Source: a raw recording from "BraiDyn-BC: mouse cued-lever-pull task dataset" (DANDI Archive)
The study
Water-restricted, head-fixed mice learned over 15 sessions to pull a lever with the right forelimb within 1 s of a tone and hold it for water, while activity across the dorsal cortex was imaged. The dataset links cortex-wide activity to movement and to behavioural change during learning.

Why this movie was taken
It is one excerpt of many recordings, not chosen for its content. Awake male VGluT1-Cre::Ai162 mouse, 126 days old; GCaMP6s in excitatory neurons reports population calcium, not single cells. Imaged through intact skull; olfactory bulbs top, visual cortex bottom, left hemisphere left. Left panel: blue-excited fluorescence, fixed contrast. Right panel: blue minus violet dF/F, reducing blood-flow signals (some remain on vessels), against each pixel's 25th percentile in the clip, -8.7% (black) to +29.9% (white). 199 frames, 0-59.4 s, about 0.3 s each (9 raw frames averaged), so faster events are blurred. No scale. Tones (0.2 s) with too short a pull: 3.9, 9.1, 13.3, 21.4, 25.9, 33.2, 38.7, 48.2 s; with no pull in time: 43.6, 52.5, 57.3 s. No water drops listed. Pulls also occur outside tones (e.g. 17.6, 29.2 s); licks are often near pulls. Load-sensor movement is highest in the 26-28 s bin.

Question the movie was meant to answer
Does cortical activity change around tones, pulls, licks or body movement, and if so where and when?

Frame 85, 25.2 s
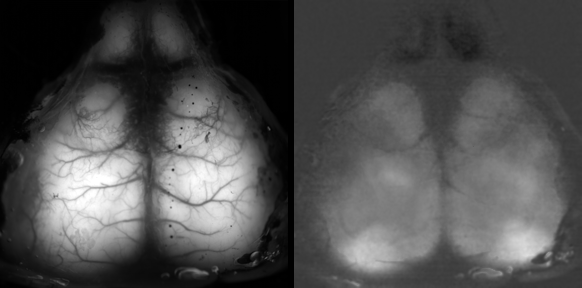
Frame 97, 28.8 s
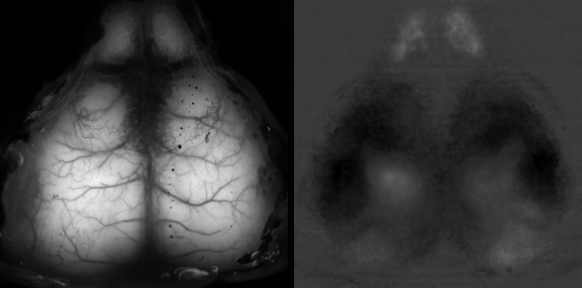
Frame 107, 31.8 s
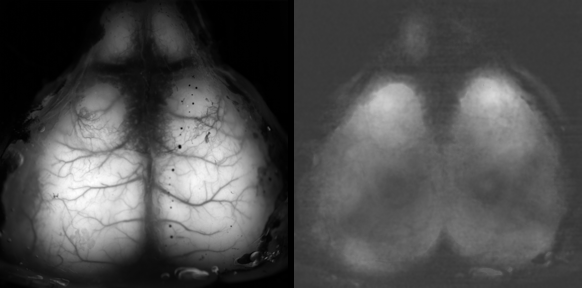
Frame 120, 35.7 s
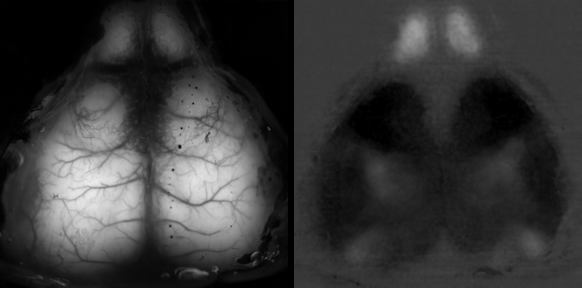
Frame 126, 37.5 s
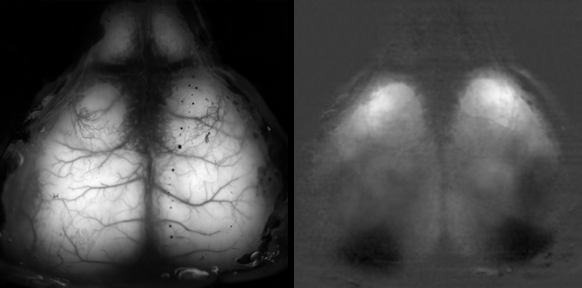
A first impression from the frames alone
A tiny right parietal focus stays active inside a low-activity surround during the frontal plateau. In close-ups at 30.3, 31.8 and 32.1 s a compact spot sits at nearly the same place in right parietal cortex. At 31.8 and 32.1 s it is ringed by lower signal, while the left patch has no matching spot. A larger right parietal patch also stands out at 37.2-37.5 s in another frontal state. The notes describe these patches as simply lagging. Inference: a small limb or trunk representation may receive tonic input, such as left hindlimb posture, while its surround is inhibited. It follows the left-biased parietal focus at 28.8 s, so a weight shift between limbs is possible. A vessel or skull feature is an alternative.

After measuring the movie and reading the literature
Small active spot inside mouse limb/trunk cortex
Once, for about a second and a half, a small spot on the right side of a mouse's cortex, probably in its hindlimb or trunk map, was brighter than the tissue around it with no match on the left; small spots are also plain in the same area in two of five other recordings, so it is more likely fine map structure than an artefact.

The tests that would decide the cause, hindlimb video, a hindlimb-evoked map and raw violet frames, could not be run. What can be shown is narrower: one episode, in 1 of 6 clips, in which a small right parietal spot was brighter than its surroundings.

In frames 107-111 the spot averages 6.1%, the ring 3.9% and tissue farther out 5.1%, while the mirror site is a hollow. Its contrast exceeds 400 random positions in those frames. About 77% of it is present in blue-excited signal alone, with violet of opposite sign, and it survives a frame difference that removes the percentile baseline (+1.51% corrected, +1.19% blue). Baseline choice and vessels therefore do not explain the spot. Violet subtraction does deepen the ring. Averaging nine frames could blur faster events but would not create a fixed small spot. A 60 s excerpt cannot say how often this happens.

Several results weaken the observation. The site drops to -4.0% at 31.5 s, so it does not stay active. Contrast as large occurs at other times. A strict all-round test passes in 3 of 11 windows, and by a modest margin. The 30.3 s and 37 s patches are different pictures.

Compact foci are plain in the same patch in 2 of 5 other movies, including two sharp mirror-image spots in another mouse. Counted against frontal and visual control boxes, focus windows are commoner in the parietal patch in 5 of 6 clips, but not in the day-4 clip, and foci also occur in control cortex. The day-10 spot is about 11 px from this one. Once patch-wide activity is removed, subfields are partly independent at best (0.55 and 0.05 for the right pair). I favour fine structure within a limb/trunk area, at about 0.6; the area name is inferred from position.

A tonic posture signal is now less likely. Contrast stayed high after the largest movement, but after only 1 of 6 large-movement bins. Surround inhibition is not shown, because the ring was above its own baseline in these frames.

The parts of the source paper read give area averages and do not describe this. The nearest paper opened, PMC10174627, already reports small, often mirrored domains in mouse sensory cortex. What is left as new is a single example.

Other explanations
1. Tonic left-limb posture with inhibited surround: posture input about 0.1, surround inhibition about 0.05. The deciding test, hindlimb video, could not be run. Surround-corrected contrast was high at 28.2-36 s (+1.09) after the largest movement bin, but strong rises follow only 1 of 6 large-movement bins (1.11; the others -0.76 to +0.29), and correlation with movement is weak at all lags (0.10-0.39). The focus is lost at 31.2-31.5 s, and in frames 107-111 the ring is above its own baseline. 
2. Blood-flow correction artefact: about 0.15 for the spot, and a likely contributor to the ring. For: broad violet rise near the site and vein; compact violet features are common. Against: 77% of contrast remains in blue and violet at the site has the opposite sign. 
3. Skull or window mark: about 0.03; contrast changes with time and sign. 
4. Chance shape in moving activity, picked from many frames: about 0.2. Equal ring scores occur elsewhere; foci also occur in control boxes. 
5. Epileptiform event: unlikely; small and slow, and the paper reports none.

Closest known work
Nearest: PMC10174627 (opened, keyword passages). Transcranial mouse GCaMP split by ICA into many domains, smaller in primary sensory areas, similar within an animal, often mirrored between hemispheres. Same: sub-areal domains in somatosensory cortex. Differs: in the passages read, no single focus in a dark ring during a task. Left as new: one such episode. 
PMC3400596 (opened, keyword passages): anaesthetised rat voltage-dye imaging; hindpaw stimulation starts at a focus and spreads. Same: compact hindpaw foci. Differs: species, evoked, milliseconds. 
PMC10097678 (opened, keyword passages): mouse forelimb proprioception; most imaged neurons code movement direction, not posture, which weakens the posture idea but concerns the forelimb. 
PMC6814845, PMC5328594: abstracts only, mesoscale hindlimb or spontaneous maps.

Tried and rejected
Fixed skull/vessel mark (rejected). Pure subtraction artefact (rejected for the spot; kept for part of the ring). Pixel-baseline artefact (rejected: frame difference keeps the spot). One steady focus through 30.3-37.5 s (rejected). Same site as day 10 (rejected, about 11 px off). Recurrence after large movements (not found: 1 of 6). Foci special to this patch (not supported: also in control boxes). A first version of the control analysis returned nothing and was rerun faster. Not available: raw frames at full rate, violet frames, hindlimb video, hindlimb map.

